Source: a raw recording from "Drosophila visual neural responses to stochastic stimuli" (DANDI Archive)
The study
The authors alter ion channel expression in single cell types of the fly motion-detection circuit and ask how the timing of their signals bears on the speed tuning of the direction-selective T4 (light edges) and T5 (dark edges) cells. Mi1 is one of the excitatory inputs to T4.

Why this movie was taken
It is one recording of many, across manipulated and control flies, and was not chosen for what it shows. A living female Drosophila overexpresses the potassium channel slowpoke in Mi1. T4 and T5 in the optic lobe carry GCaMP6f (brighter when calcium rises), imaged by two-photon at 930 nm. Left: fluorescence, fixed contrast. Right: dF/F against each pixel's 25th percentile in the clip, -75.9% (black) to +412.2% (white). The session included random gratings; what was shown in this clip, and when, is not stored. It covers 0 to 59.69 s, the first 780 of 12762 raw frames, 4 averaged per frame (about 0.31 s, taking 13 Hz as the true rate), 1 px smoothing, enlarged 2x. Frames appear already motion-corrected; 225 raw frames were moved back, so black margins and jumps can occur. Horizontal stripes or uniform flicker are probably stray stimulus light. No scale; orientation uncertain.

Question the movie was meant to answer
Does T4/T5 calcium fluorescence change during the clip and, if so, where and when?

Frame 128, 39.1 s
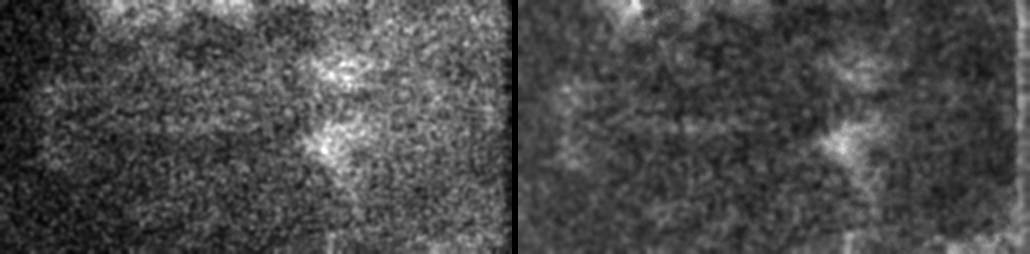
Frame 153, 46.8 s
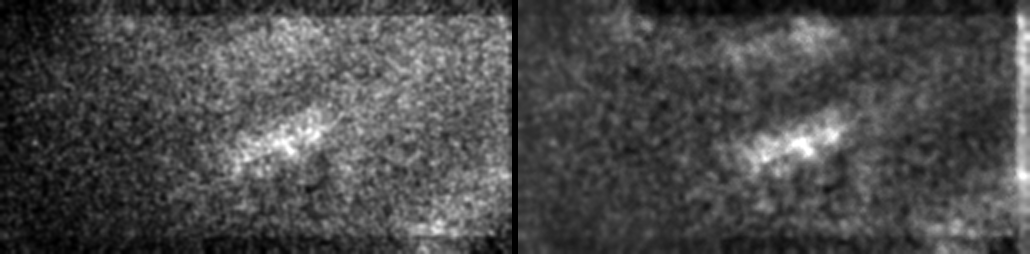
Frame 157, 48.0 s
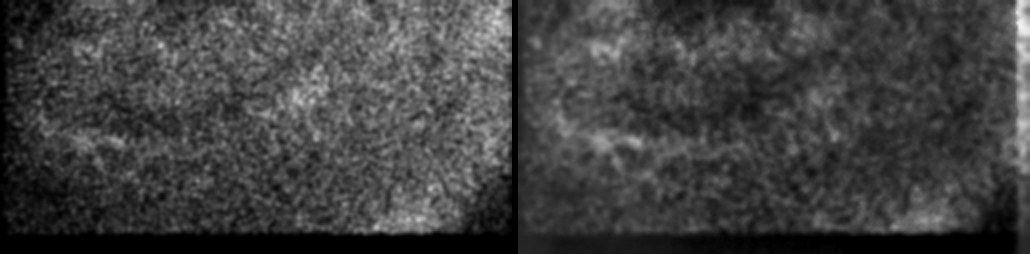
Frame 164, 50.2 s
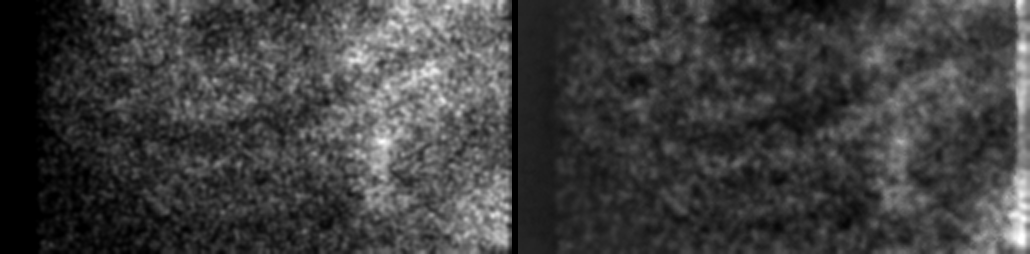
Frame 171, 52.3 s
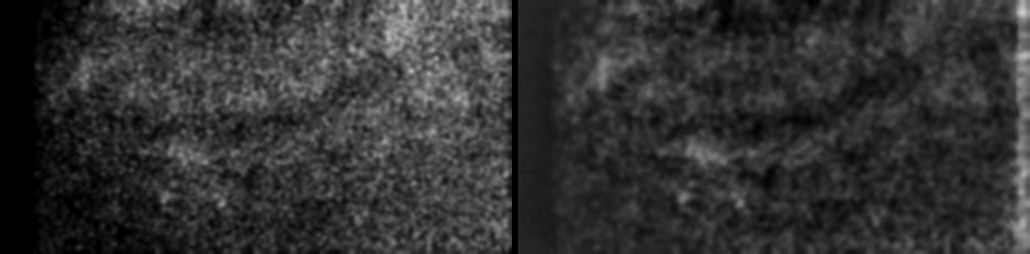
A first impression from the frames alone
Paired patches advance in step on both sides of the gap in the fourth sweep, but only briefly in the third. Seen in frames: at 46.8 s a broad patch lies across the gap almost opposite the bright border stretch, and by 47.7 s both have moved toward the weakly labelled side and remain roughly opposite. In the third sweep a patch across the gap is strong at 33.8 s, weak at 34.2 s and absent beside the intense border at 35.1 s. Inference: the pair may be one retinotopic position seen twice. One guess is T5 dendrites in the outer lobula facing T4/T5 terminals in the nearest lobula plate layer. A dark edge would then light both sides, and a light edge mainly the terminals, because T4 dendrites lie in the medulla. That would separate T4 from T5 within a single plane. Against it, the signal across the gap was not absent in the third sweep, and margins jump at 47.1 s.

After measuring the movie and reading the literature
Faint second wave beside a visual motion wave
In a fly's visual brain, a bright patch travelling along one side of a dark gap was accompanied by a fainter patch on the other side in two sweeps, and a similar pair was seen in two other flies; the two sides may be matching maps of the visual field, but blurred light explains part of it and the tissue was not identified.

T4 and T5 cells receive input in one neuropil and send output to the lobula plate; both are maps of the visual field. The first reader asked whether two patches on either side of a dark gap are one visual position seen twice.

The tests that would settle this cannot be run: edge polarity is not stored, four directions cannot be labelled, and there is no stain or stack. What follows is about movement of signals.

In the main fly the pair is real in 2 of 2 measurable sweeps, with limits. In the fourth, across and border signals co-move (r = 0.82) and still do when gap light is removed (0.77), but the across peak sits near the border peak in only 3 of 6 frames, displaced by 6-22 px, and registration is poor. In the third, the across signal falls from 82 to 1 unit by frame 115 as the border brightens, as the reader said; its co-movement drops from 0.66 to 0.34 without gap light.

Two of five other movies had a measurable gap, one a control. In both, waves run one way in sweeps 1-2 and the opposite way in 3-4, favouring different bands of the border-side tissue (8 of 8 sweeps). This resembles lobula plate layers with opposite preferred directions. The far side moved with them in 7 of 8 sweeps at p<0.05, and it responds in both directions, as mixed T5 dendrites would. That identity is inference.

Several results went against me. I had read a lead in one direction and a lag in the other as two displaced maps; with the border as reference throughout, the lag remains in 4 of 4 right-to-left sweeps but a lead occurs in 0 of 4. Gap light equals or exceeds the far signal in 7 of 8 sweeps, so blur contributes, though a residual remains in 8 of 8. The main fly's contrast between sweeps 3 and 4 repeats in 0 of 2 flies, and the ratio does not differ between those sweeps away from the left end.

Could the processing make it? Averaging four raw frames (0.31 s), smoothing, and motion correction that moved 225 of 780 raw frames can smear patches, blur a one-frame lag and create the late step; they would not readily produce travelling waves in steadier flies. The excerpt covers only the first minute. I measured the fluorescence panel, so the change-panel baseline is not the cause.

The nearest paper opened, PMC5582866, has the layer order but shows no facing-side signal in the passages read. The claim covers three flies and no mechanism.

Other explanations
(1) Scattered or out-of-focus border light as the whole cause: about 20%. For: gap peak equals or exceeds far peak in 7 of 8 sweeps; gap plus border explain 44-60% of far variance in 5 of 8 (7-21% in 3); main sweep 3 falls to r = 0.34. Against: residual above quiet in 8 of 8; main sweep 4 stays at 0.77.
(2) Edge polarity decides the across signal: about 10%. For: across/LP ratio at x>110 is lower in sweep 2 than 1 in 2 of 2 flies (0.15 vs 0.33; 0.08 vs 0.28). Against: sweeps 3 and 4 equal in 2 of 2 (0.21 vs 0.20; 0.14 vs 0.12); the main fly has the opposite order for 3 and 4. Polarity not stored.
(3) Drift or z motion produces the main fly's third/fourth difference: about 60% for that difference. For: jumps, poor fits, no repeat in 0 of 2 flies. Against: the fall in sweep 3 occurs in steadier frames.
(4) Across tissue is another lobula plate layer: about 15%; response to both directions speaks against it. 
(5) Across tissue is medulla layer 10 (T4 dendrites): about 15%, not excluded.
(6) Uniform stimulus flicker: about 1%; the signals travel.

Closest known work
Nearest opened: PMC5582866 (passages). Same: T4/T5 of four subtypes project to four lobula plate layers, layer 1 frontal front-to-back, layer 2 back-to-front; optic lobe retinotopic. Differs: recordings in the lobula plate, no signal on a facing neuropil in the passages read. Left as new: only seeing both sides move in one plane. PMC7069908 (review, opened): T5 dendrites in posterior lobula, T4 ON, T5 OFF; no paired waves in passages read. PMC5047565 (opened): two-photon maps of T4/T5 terminals by direction, gratings, lobula plate. PMC13211874 (opened): GCaMP6f in T4/T5 terminals by layer; no lobula pairing in passages read. PMC6338461: abstract only. Maisak et al. 2013 not opened.

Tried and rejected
Wide-range gap registration hit its limits in several frames of f147-160. Plain within-frame correlation was confounded by static structure. Odd/even polarity reading (near/border 1.13, 0.63, 0.38, 0.18 in the control) failed for sweeps 3 vs 4 with matched bands. A lead-lag flip used the deep band as reference in sweeps 1-2 and the border in 3-4; with the border throughout, the lead vanished, so it is withdrawn. A check spatial lags in the steady flies are mixed (10, 10, 30, 0; 25, -40, 25, 40 px). rec_15982879 and rec_15983044 had no usable gap; rec_15982809 seen only as mean/SD images and a trace.

